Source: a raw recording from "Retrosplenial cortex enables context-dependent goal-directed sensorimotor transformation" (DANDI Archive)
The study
Thirsty head-fixed mice learn to lick for water within 1 s of a brief deflection of one whisker, but only while one of two background noises plays (alternating every 20 trials). Licking after a tone is always rewarded. The authors ask how context changes the flow of cortical activity from sensation to movement.

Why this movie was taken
It is one of many recordings from calcium-indicator mice and calcium-insensitive controls; it was not chosen for its content. Awake mouse RD043, left dorsal cortex through the cleared skull, widefield; single cells are not resolved. GCaMP6f in layer 2/3 excitatory neurons (line inferred): brighter means more population calcium, but blood volume and movement also alter brightness. One dF/F panel, -1.0% (black) to +3.2% (white), each pixel's 25th percentile subtracted; no haemodynamic correction. Anterior right, lateral up, midline at bottom; top right corner is outside the brain. 200 frames, 0.15 s each (15 raw frames averaged). Pink noise (whisker not rewarded). Whisker 2.9 s (first lick ~3.4 s, no water); tone 10.6 s (lick ~11.0 s, water); whisker 19.8 s (lick ~20.2 s, no water). Other movements unlisted. Approximate positions (x,y %): whisker S1 (36,42), whisker S2 (34,26), auditory (26,18), tongue/jaw S1 (61,41), tongue/jaw M1 (74,52), anterolateral motor (80,66), whisker M1/M2 (70,81), retrosplenial (43,90).

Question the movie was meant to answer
Does brightness change around each stimulus and lick, where and when, and do whisker and tone trials differ?

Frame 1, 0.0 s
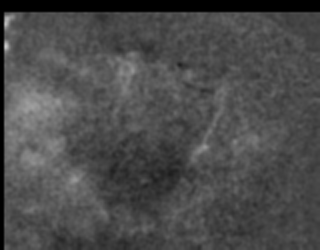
We are looking at the left dorsal cortex of an awake, thirsty mouse, where layer 2/3 excitatory neurons carry GCaMP6f. Spiking lets calcium into these cells, and the pooled fluorescence, including that of their dendrites and axons, follows population activity with a lag of tens to hundreds of milliseconds. Whisker deflection normally reaches whisker S1 through brainstem and thalamus, then S2 and whisker motor cortex; tone reaches auditory cortex. Licking engages tongue/jaw sensory and motor areas and anterolateral motor cortex, with reafference from the moving tongue and jaw. Here pink noise makes the whisker unrewarded while the tone still earns water, so the test is whether sensory activity is passed on to action differently.

No stimulus has come yet, and the cortex is in uneven spontaneous activity. Posterior cortex, probably visual and neighbouring association areas, is modestly above its baseline, while the territory medial to whisker S1, probably limb and trunk cortex, is near or below it. Whisker S1, auditory and frontal motor areas show no strong focal activation. The thin bright line beside tongue/jaw S1 follows a surface vessel, so it more likely reports blood volume or slight brain movement than neuronal calcium. One frame cannot say whether the animal is quiet or moving.

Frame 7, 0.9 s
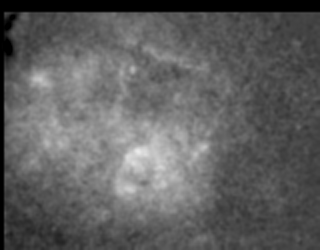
Limb and trunk somatosensory cortex, medial to whisker S1, switches from below baseline to the most active region in view, although no stimulus has been given. Its depression fades over about half a second. A focus then appears near the medial border of whisker S1 at 0.8 s, and by 0.9 s several strong patches have spread medially and somewhat posteriorly. The cause is probably a self-initiated limb or postural movement, with reafferent touch and proprioception driving layer 2/3 neurons, perhaps alongside motor-related input.

Reversed contrast at the skull-window edge and along a lateral vessel in the last frame shows that the brain shifted, which fits body movement. That shift may distort the pattern, but limb cortex had been rising since 0.3 s, before the edges changed, and its patches are compact, which favours calcium over displacement or blood. Posterior activity becomes more diffuse, while tongue/jaw motor, anterolateral motor and whisker motor cortex stay near baseline. The coming whisker deflection will therefore meet a cortex that is not at rest.

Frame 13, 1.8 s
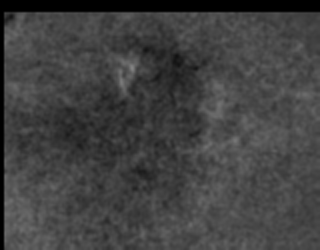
The spontaneous event peaks a second time and then ends, leaving posterior and somatosensory cortex at or below baseline about a second before the whisker moves. Limb and trunk cortex dims slightly, then surges at 1.2 s, suggesting a second burst of movement or feedback. A separate patch near auditory cortex and posterior to whisker S2 strengthens with it and outlasts it, fading by about 1.7 s. No tone has played, so this is probably movement-related, self-generated sound or spontaneous activity.

Limb cortex loses most of its signal between 1.2 and 1.5 s, compatible with firing stopping and GCaMP6f calcium being cleared. Whisker S1 and cortex posterior to it then sink lowest by 1.8 s. This could be reduced firing, but delayed blood inflow absorbing light may contribute, and the darkening along lateral vessels supports blood volume or residual brain shift. A faint patch persists near tongue/jaw S1, while frontal motor areas show no clear activation.

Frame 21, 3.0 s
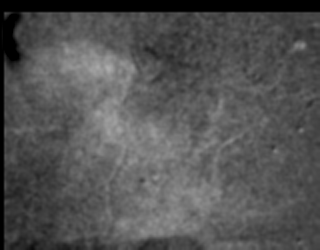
The whisker deflection is followed within about one frame by a calcium rise in whisker S1 and a stronger lateral rise spanning the whisker S2 and auditory areas. This onset is much faster than a blood-volume response and precedes the first lick, so a thalamocortical sensory volley passed on through S1 and S2 is the likeliest cause. Sound from the stimulator could explain the auditory part. At 0.15 s per frame, the order of S1 and S2 cannot be read.

The response adds to activity already under way: limb and trunk cortex recovers from its depression from about 2.4 s, before the stimulus, probably with another movement. Medial cortex bordering whisker M1/M2 also brightens further after the deflection, which may be spread to whisker motor cortex or ongoing movement. Tongue/jaw M1 and anterolateral motor cortex show no broad rise yet. Abrupt darkening at the posterolateral and midline edges indicates brain shift, so the finer pattern is uncertain.

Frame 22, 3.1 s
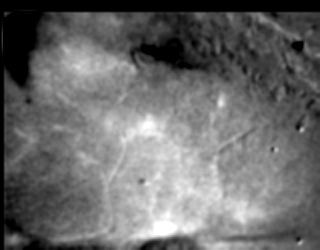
Within one frame of the sensory response, the signal spreads to limb and trunk cortex and to medial and lateral frontal cortex, still about a quarter of a second before the first lick. A strong focus appears anteromedial to whisker S1, probably in limb cortex. Others appear beside the midline and in whisker M1/M2, while the S2/auditory response persists and whisker S1 itself shows little further gain. The whisker M1/M2 rise fits the known S1-to-motor cortex projection, but a whisk or body movement evoked by the deflection could produce it too.

The limb focus lies close to the one that opened the unprompted event at 0.8 s, so movement and its feedback probably explain much of this spread. Tongue/jaw M1 and anterolateral motor cortex also rise by 0.7–1.0%, broadly and without a distinct focus. The brain clearly shifts: vessels gain paired light and dark edges and the lateral and posterior margins blacken. Calcium-insensitive fluorescence also brightens in midline and frontal cortex in this kind of task (PMC8285666), so the diffuse midline and frontal rise cannot be read as calcium with confidence.

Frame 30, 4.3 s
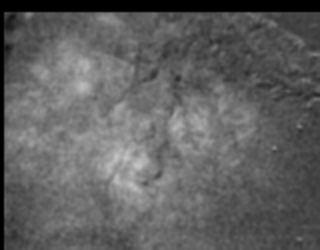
The largest response so far comes after the first lick, but in medial limb and trunk cortex rather than in the tongue and jaw areas. The focus bordering whisker S1 persists to 3.6 s. A second then grows medial to it, possibly in hindlimb or trunk cortex, exceeds the display range from 3.8 to 4.1 s and largely collapses by 4.2 s. This rapid rise and fall, compact and strongest after the window edges relax, fits a burst of population calcium, probably from body movement and its feedback accompanying the unrewarded lick.

Anterolateral motor cortex peaks at 3.3 s, about 1.3% above its pre-stimulus level, and has lost half of that by about 3.7 s, falling as the brain shift relaxes. Tongue/jaw S1 peaks slightly later, at 3.6 s and about +1.9%, and weak patches remain around it at 4.3 s, possibly orofacial feedback. A focus near the S2/auditory border peaks about 3.9 s and outlasts the limb burst, so the brief deflection alone is unlikely to sustain it. Posterior cortex also rises strongly.

The midline and medial frontal foci vanish as the brain-shift edges relax, so brain shift probably explains much of the spread noted at 3.1 s.

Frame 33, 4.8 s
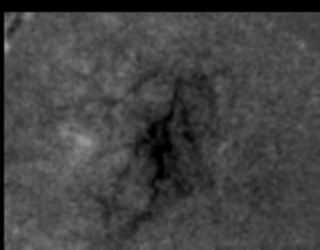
A delayed blood response now appears over limb cortex as the calcium event dies away. By 4.5 s a branching surface vessel between whisker S1 and tongue/jaw S1 is dark along most of its length, deepest where it runs beside the limb focus, and its far medial end follows by 4.8 s. By then the tissue around it is dark too. The vessel is probably an artery dilating after the limb burst about a second earlier: active neurons and astrocytes relax arteriolar muscle, and the added haemoglobin absorbs excitation and emitted light. Darkening without paired bright edges argues against brain shift as the main cause. The low signal here is therefore not reliable evidence of neuronal silence, which supports the blood-volume reading at 1.8 s.

The lateral S2/auditory and tongue/jaw patches fade progressively. A hindlimb or trunk focus sharpens at 4.7 s, then collapses within one frame, so abruptly that spreading absorption probably adds to the end of firing. A small posterior focus follows, probably in association or visual cortex.

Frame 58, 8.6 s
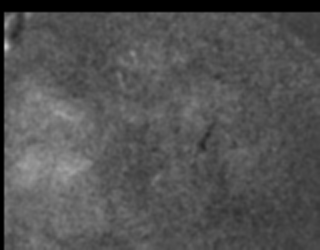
The blood response over limb cortex deepens, is interrupted by a brief, probably self-initiated movement, and then drains slowly while no stimulus drives the cortex. The darkening spreads from the vessel into surrounding tissue and whisker S1, and is at the bottom of the display range over limb cortex from 5.1 to 5.4 s, about 1.5 s after the limb calcium burst. That delay and the spread from artery to parenchyma fit functional hyperaemia, and strengthen the earlier vascular reading.

At 5.6 s the posterior margin and posterior cortex darken and a lateral vessel brightens as the brain shifts. Whisker S1 and limb cortex then jump by roughly 1% by 5.9 s, leaving a small limb focus. This is much faster than blood drainage and outlasts the shift, so a movement-related calcium rise is likely. Medial limb and trunk cortex dims again and stays near or below baseline until about 8 s, far longer than GCaMP6f decay needs.

As the shadow lifts, posterior cortex, probably visual and association areas, brightens steadily from about 7.2 s and holds separate, shifting patches by 8.6 s. Spontaneous calcium activity is the likeliest cause, though falling blood volume may add to it. A short vessel between tongue/jaw S1 and M1 darkens from about 7.2 s, most at 8.0 s, and partly recovers, probably a small local dilation. Frontal motor areas remain near baseline two seconds before the tone.

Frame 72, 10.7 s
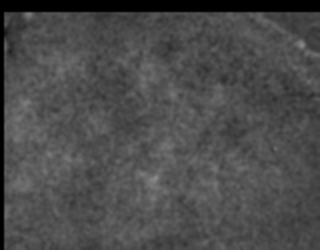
Spontaneous activity in posterior cortex breaks into brief local events before the tone, and no strong auditory response has followed yet. The separate patches at 8.6 s fade into a diffuse signal. A curved strip then appears just behind whisker S1 at 9.9 s and is gone by 10.4 s, when a different posterior patch is active. That turnover favours transient calcium in local groups of layer 2/3 neurons over blood volume, although a vessel may contribute to the strip. The dark vessel near tongue/jaw cortex clears, consistent with its dilation ending.

At 10.7 s, just after tone onset, auditory cortex shows at most a faint rise, weaker than the S2/auditory response one frame after the whisker. GCaMP6f lag or timing within the averaged frame could explain this. The brain margins change contrast since 10.4 s, suggesting that the animal has begun to move before the 11.0 s lick. Tongue/jaw M1 and anterolateral motor cortex show no focal activation; the slight recovery over limb cortex could reflect movement or brain shift.

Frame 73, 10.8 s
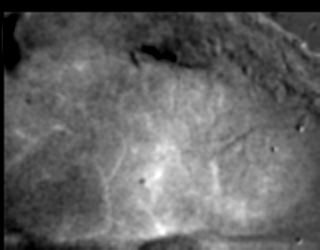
About 0.2 s after the tone and just before the recorded lick, a large part of central and frontal cortex brightens within one frame. Limb and trunk cortex leads, with patches from the medial border of whisker S1 toward the midline, and the rise extends into tongue/jaw S1, whisker M1/M2 and, more weakly, anterolateral motor cortex. The frontal spread is similar in extent and size to the one that followed the whisker deflection, also before the lick. It may include preparation for the rewarded lick, but limb and postural movement with its feedback probably dominates, because similar limb foci accompanied the earlier events.

Auditory cortex gains only modestly, with a small focus nearby, so the tone's sensory response is not the main signal. Posteromedial cortex stays low, so the rise is not uniform.

The brain has shifted strongly, blackening its margins and outlining vessels. In a GFP control mouse of this dataset, movement around licking brightens frontal and medial cortex by about 0.6–1.5% just as quickly, so speed does not prove calcium in whisker M1/M2, the midline or anterolateral motor cortex. The rises of more than 1% in limb cortex and tongue/jaw S1 are larger than in that control and more likely include calcium.

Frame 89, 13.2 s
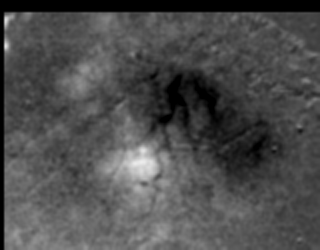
The broad central and frontal signal outlasts the tone and continues through rewarded licking, then gives way to a blood response. Limb cortex, tongue/jaw M1 and anterolateral motor cortex stay elevated to about 11.9 s, while tongue/jaw S1 declines from 11.1 s. Their peaks are only slightly higher than around the unrewarded lick (anterolateral motor cortex about +1.6% against +1.3%), but the anterolateral rise lasts about 1.5 s instead of 0.6 s. Repeated licking, drinking and orofacial feedback may sustain it. The brain shift lasts equally long, however, so movement itself may hold up much of the frontal signal. The midline focus disappears as the brain-shift edges relax, so it is less trustworthy.

Between 11.9 and 12.5 s a branching artery darkens nearly together along its lateral trunk and its medial branch, and tissue across tongue/jaw S1 and M1 darkens by 13.2 s. Dilation thus extends further into orofacial cortex than after the whisker trial, fitting greater local demand; low signal there cannot be read as silence.

Limb cortex bordering whisker S1 dims around 12.4 s, then forms a compact focus by 12.8 s that strengthens to 13.1 s, alongside an S2/auditory patch. With no new stimulus, renewed movement is the likeliest cause.

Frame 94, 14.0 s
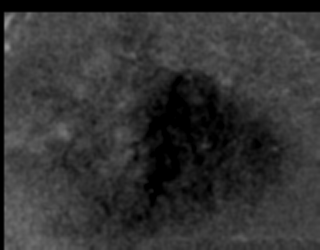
The late burst in limb cortex ends while blood-related darkening spreads medially through the same territory. The focus bordering whisker S1 weakens and spreads out from 13.3 s, and little of it is left by 14.0 s. The S2/auditory patch peaks slightly later, around 13.3–13.5 s, then also fades. The relief along anterior vessels disappears between 13.5 and 13.7 s, indicating that the brain has settled, so both events probably belonged to a bout of movement that has now stopped.

The artery's medial branch, already dark before the burst, shows only as short segments beside the bright focus, then stands out continuously by 13.7 s and merges with dark tissue by 14.0 s. The artery therefore seems to have dilated along its length earlier, and what now moves medially is the darkening of the tissue it supplies, partly because the calcium burst that masked it is ending. The added blood probably serves demand from both the licking period and this burst. Falling calcium and added haemoglobin overlap, so the speed of the limb decline overstates how quickly firing stopped. Posterior cortex shows little change.

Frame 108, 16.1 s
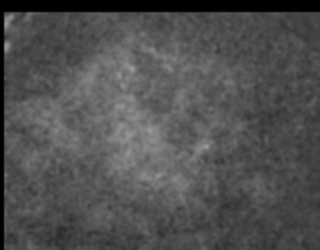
As the blood response drains, a broad, weak calcium rise emerges across posterior, whisker and limb cortex with no stimulus. The dark arterial territory clears first near its lateral trunk and last at its medial end. Meanwhile a second, diffuse depression develops behind whisker S1, probably in association and visual cortex, and is deepest near 15.0 s. It outlines no vessel, so reduced firing and delayed blood inflow are both possible.

That depression lifts in two quick steps, one at 15.3 s together with limb cortex and one between 15.6 and 15.8 s, when much of the cortex brightens. Each step is faster than the slow drainage after the whisker trial, so renewed firing probably adds to falling blood volume. The S2 border brightens early; patches in posteromedial cortex come and go, then whisker S1 and adjoining limb cortex lead by 16.1 s. The window margins stay stable, favouring spontaneous activity over vigorous movement. Frontal motor areas remain near baseline. The bright streak between tongue/jaw S1 and M1 follows a vessel, perhaps one narrowing after dilation.

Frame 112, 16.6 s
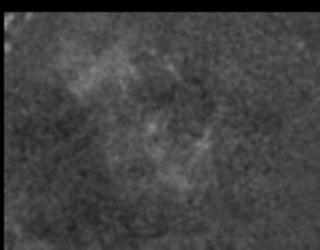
The broad spontaneous rise breaks into local events and then collapses, leaving cortical areas active at different times. By 16.4 s activity has condensed into two foci, one in limb cortex at the medial border of whisker S1 and one far posterior, probably in visual cortex. Both weaken by 16.5 s and largely fade by 16.6 s, when posterior and medial cortex also drop below their surroundings. A fall within about 0.3 s fits local firing stopping and GCaMP6f calcium clearing better than blood inflow, and no vessel darkens first. This supports the earlier reading that firing contributed to the rise.

Lateral cortex at and just behind the S2/auditory area instead brightens modestly between 16.5 and 16.6 s, with a sharp posteromedial border. With no tone, this is probably spontaneous or driven by background noise. The streak between tongue/jaw S1 and M1 persists through this turnover, supporting a vascular source. The margins remain stable, so vigorous movement is unlikely, and frontal motor areas stay quiet.

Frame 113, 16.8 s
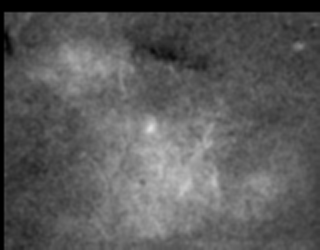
A new unprompted event starts, as limb and trunk cortex switches within one frame from near baseline to broadly active, three seconds before the next whisker deflection. The focus at the medial border of whisker S1, faint at 16.6 s, sharpens, and activity spreads from there toward the midline. A weaker patch appears in frontal cortex between anterolateral motor cortex and whisker M1/M2; tongue/jaw S1 also rises by about 0.5%, without a focus of its own.

A lateral vessel darkens abruptly and the posterolateral margin reverses contrast, as at 0.9 s. The brain has therefore shifted, and a self-initiated body movement with limb feedback is the likeliest cause. The frontal patch may be motor-related input, and no lick is listed here. Streaks along vessels are less trustworthy. The diffuse rise between them is too fast for blood inflow, but movement alone can brighten medial and frontal cortex in calcium-insensitive mice, so the limb focus is the firmer evidence of calcium.

The S2/auditory patch strengthens and extends posteriorly. Its rise began before the limb spread, so the activity I called spontaneous or noise-driven may instead have been the start of this movement-related event.

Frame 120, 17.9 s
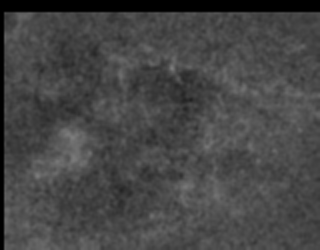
Limb and trunk cortex reaches the peak of its unprompted event and then falls quiet. Its core, medial to whisker S1, nears the top of the display range at 17.0 s, is weak by 17.4 s and is almost gone by 17.9 s, as expected when firing stops and GCaMP6f calcium clears. The lateral vessel switches from dark to bright by 17.0 s, then fades as the margins relax, so a brief self-initiated body movement remains the likeliest cause. The faint frontal patch disappears early, without a tongue/jaw focus.

The S2/auditory response ends more slowly, leaving a small focus in whisker S1 at 17.4–17.7 s, possibly from self-generated whisking or touch. A stronger patch farther posterior, probably visual cortex, appears by 17.6 s and persists, so posterior activity outlasts the limb burst.

Tissue between whisker S1 and tongue/jaw S1 darkens from 17.6 s. Its delay and arterial territory suggest early blood inflow, although reduced firing may contribute.

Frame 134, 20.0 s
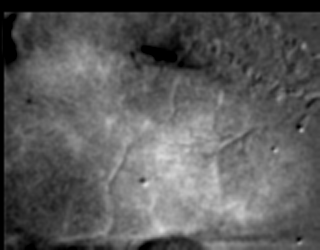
The second unrewarded whisker deflection reaches a cortex already engaged by movement. Limb and trunk cortex is broadly active by 19.6 s, about 0.2 s before the stimulus, as window edges and vessels shift contrast. In the frame of the deflection, at 19.8 s, the S2/auditory area starts to brighten while limb cortex pauses; whisker S1 joins only at 20.0 s and gains less, resembling the first trial's sensory response but weaker. The deflection probably contributes, although other posterior cortex rises in the same frame as the edges relax.

By 20.0 s, still before the lick, limb activity has intensified and the signal has spread to the midline and whisker M1/M2, reaching anterolateral motor cortex more weakly. This medial and frontal rise coincides with renewed strong brain shift, so it mixes possible sensorimotor spread with movement and its optical effects.

Earlier, posterior cortex, probably visual, rekindles after a dip at 18.1 s and broadens by 19.2 s; its medial part falls below baseline at movement onset, suggesting a change of state, though brain shift may add to this. The dimming between whisker and tongue/jaw S1 largely lifts by 18.6 s, so that blood response was small or partly reduced firing.

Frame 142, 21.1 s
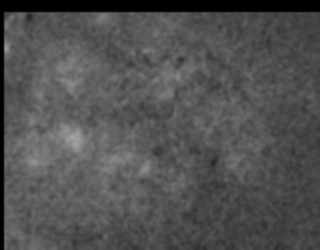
Frontal and limb signals peak just before and around the second unrewarded lick, decline, and are followed by a separate burst in medial limb cortex. At 20.1 s, limb and trunk cortex, whisker M1/M2 and the midline brighten further, with brain shift still strong. By 20.4 s the vessel relief has nearly gone and medial limb cortex has lost nearly half its signal, yet a broad rise remains across limb, tongue/jaw and frontal motor cortex. Some of it may be real calcium, but the lateral margin is still dark and the frontal part fades in step with the shift.

Frontal cortex is largely quiet by 20.7 s, unlike the longer elevation during rewarded licking. Medial limb or trunk cortex instead rises again and peaks then, compactly, about 0.9 s after the deflection and 0.5 s after the lick, as in the first whisker trial. The repeat suggests a movement linked to licking, with its feedback. It collapses by 21.1 s; darkening along its anterior edge could be early blood inflow or reduced firing.

A patch beside auditory cortex fades more slowly, and a small posterior focus, probably association or visual cortex, outlasts the limb burst.

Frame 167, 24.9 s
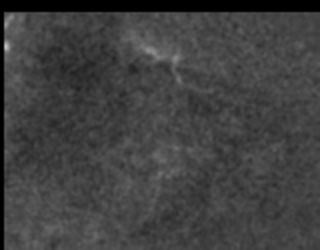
Posterior, whisker and limb cortex fall into a deep, broad depression after the lick-related burst, rebound briefly without a stimulus, then quieten. From 21.3 s a short medial stretch of the artery over limb cortex darkens first, and the tissue around it is lowest by 21.6–21.9 s, about 1 s after the limb peak, which fits functional hyperaemia. Its lateral trunk hardly changes, so this dilation is smaller than the earlier two. Limb cortex partly recovers by 22.4 s while the low point lies in posterior cortex, so reduced firing probably contributes. Recovery by 23.1 s is much faster than after the first whisker trial.

By 23.7 s limb cortex brightens broadly, with patches in posterolateral cortex behind the S2/auditory area. The rise contracts to one medial limb focus at 24.3 s and is nearly gone by 24.9 s, as posterolateral cortex darkens. This is probably spontaneous calcium activity or a small movement; frontal motor areas stay quiet.

A surface vessel lateral to whisker S1 and tongue/jaw S1 brightens by 23.7 s and stays bright as tissue signal fades. It has only regained its level from before the tone, so recovery toward resting blood content is as likely as active constriction.

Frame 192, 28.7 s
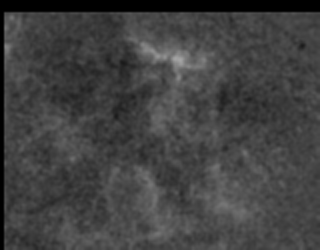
Without a stimulus, the cortex passes through a sequence of local spontaneous events rather than one shared rise and fall. Posterior cortex, probably visual, flashes at 25.5 s, is much weaker one frame later and shrinks to a small patch by 26.1 s. Limb and trunk cortex brightens modestly at 25.8–26.0 s. A compact focus then appears in medial limb or trunk cortex at 26.6 s, gives way to a broader limb rise peaking at 27.2 s and is mostly gone by 28.1 s, while patches beside auditory cortex and farther posterior outlast it, then fade. This turnover fits transient layer 2/3 calcium. The window margin changes between 26.7 and 27.4 s, so a small movement may contribute to the broader limb event, although the compact focus was already present.

Whisker S1 and neighbouring cortex dim from 28.1 s, through reduced firing, delayed blood inflow or both. A curved rim outlasts the limb focus and may be partly vascular. The lateral surface vessel stays bright and brightens further after 27.5 s; because it also brightened with earlier shifts, residual displacement may explain this as well as lower blood content. Whisker M1/M2 shows only a weak patch, and orofacial and anterolateral motor cortex show no lick-like activation.

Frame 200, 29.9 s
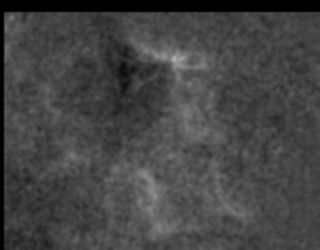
Limb cortex produces one more weak, unprompted calcium rise, while a recurring, probably blood-related darkening returns beside the S2 border. From 28.8 s a diffuse rise spreads across limb and trunk cortex, peaks around 29.1–29.4 s and has largely subsided by 29.7 s, leaving a weak patch medial to tongue/jaw S1 at 29.9 s. Posteromedial cortex dips meanwhile, then partly recovers. The window margins stay stable, so vigorous movement is unlikely.

Between S2 and whisker S1, a narrow dark line clears around 29.0 s, then darkens again and widens after 29.4 s, and the adjoining tissue, including part of whisker S1, is dim by 29.9 s. Its line shape favours dilation, perhaps a delayed response to the earlier lateral and limb activity, though reduced firing may contribute.

The curved medial rim persists as a thin line while limb activity rises and falls, strengthening its vascular reading. The weak whisker M1/M2 patch I noted earlier also narrows to a curved line, so it too may be partly vascular. Orofacial and anterolateral motor cortex show no lick-like activation.

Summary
Thalamocortical input excites layer 2/3 neurons, sensorimotor areas pass activity on, movement returns feedback, and arteries dilate where demand rises. Here GCaMP6f rises repeatedly in limb and trunk cortex, unprompted at 0.8–1.4 s, 5.7–5.9 s and 16.8–17.4 s, probably with self-initiated movement. After the 2.9 s whisker deflection, whisker S1 and, more strongly, the S2/auditory area rise by 3.0 s; limb and frontal cortex follow at 3.1 s, and medial limb cortex peaks at 3.8–4.1 s. After the 10.6 s tone, central and frontal cortex brightens at 10.8 s and stays elevated through rewarded licking to about 11.9 s. The 19.8 s deflection meets movement already under way; medial limb cortex peaks again at 20.7 s. Dark branching vessels and surrounding tissue follow at 4.5–8 s and 12–15 s, and more weakly at 21.3–22.4 s, indicating probable functional hyperaemia. Between events, posterior and limb cortex produce brief local, probably spontaneous activity.

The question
The movie answers partly. Brightness changes around every stimulus and lick. The first whisker deflection gives the clearest sensory response (S1 and S2/auditory, 3.0 s); the second gives a weaker one (19.8–20.0 s), and the tone little distinct auditory response (10.7–10.8 s). All three trials then show a similar central and frontal rise before the lick. Anterolateral motor cortex gains about 1.3%, 1.6% and 1.0% (first whisker, tone, second whisker), so duration differs more than size: about 0.6 s, 1.5 s and 0.5 s. But that duration matches the brain shift, and a GFP control mouse of this dataset shows frontal and medial rises of about 0.6–1.5% around licking, as fast as these. Calcium-insensitive signals at the midline and frontally (PMC8285666) and about 1% with running onset (PMC12119086) are known. The S1/S2 response, compact limb foci and tongue/jaw S1 rises are the likeliest calcium; frontal and midline changes are not secure. One tone trial, water, movement and uncorrected blood volume prevent attributing differences to stimulus or context, and no whisker-rewarded block is shown.

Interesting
1. Medial limb or trunk cortex peaks about 0.4–0.5 s after both unrewarded licks (3.8–4.1, 20.7 s). This could be a postural movement linked to licking: it peaked somewhat earlier after an earlier lick in another whisker trial of this mouse, and was absent at that delay in two no-lick whisker trials of a different mouse. Confidence is moderate that it is movement-related, low that its timing is fixed. Test: body video, many trials, and lick-free trials in this mouse.

2. After drinking, the artery darkens nearly together along its lateral trunk and medial branch (11.9–12.5 s), and tissue darkening then extends into orofacial cortex by 13.2 s and limb cortex by 14.0 s. Fast conducted dilation would fit; in awake mice it runs from arterioles upstream at about 1.6 mm/s (PMC7481125), close to what these frames can resolve. Confidence is high for a vascular source, low for any direction. Test: faster reflectance imaging at haemoglobin-absorbing wavelengths, vessel-diameter measurement and more calcium-insensitive controls.

3. A lateral surface vessel regains its pre-tone brightness by 23.7 s and exceeds it after 27.5 s while motor areas stay quiet. It may hold less blood, or the brain may rest slightly displaced, since the same vessel changes with every movement. Confidence is low for constriction. Test: register the raw frames and track vessel diameter.

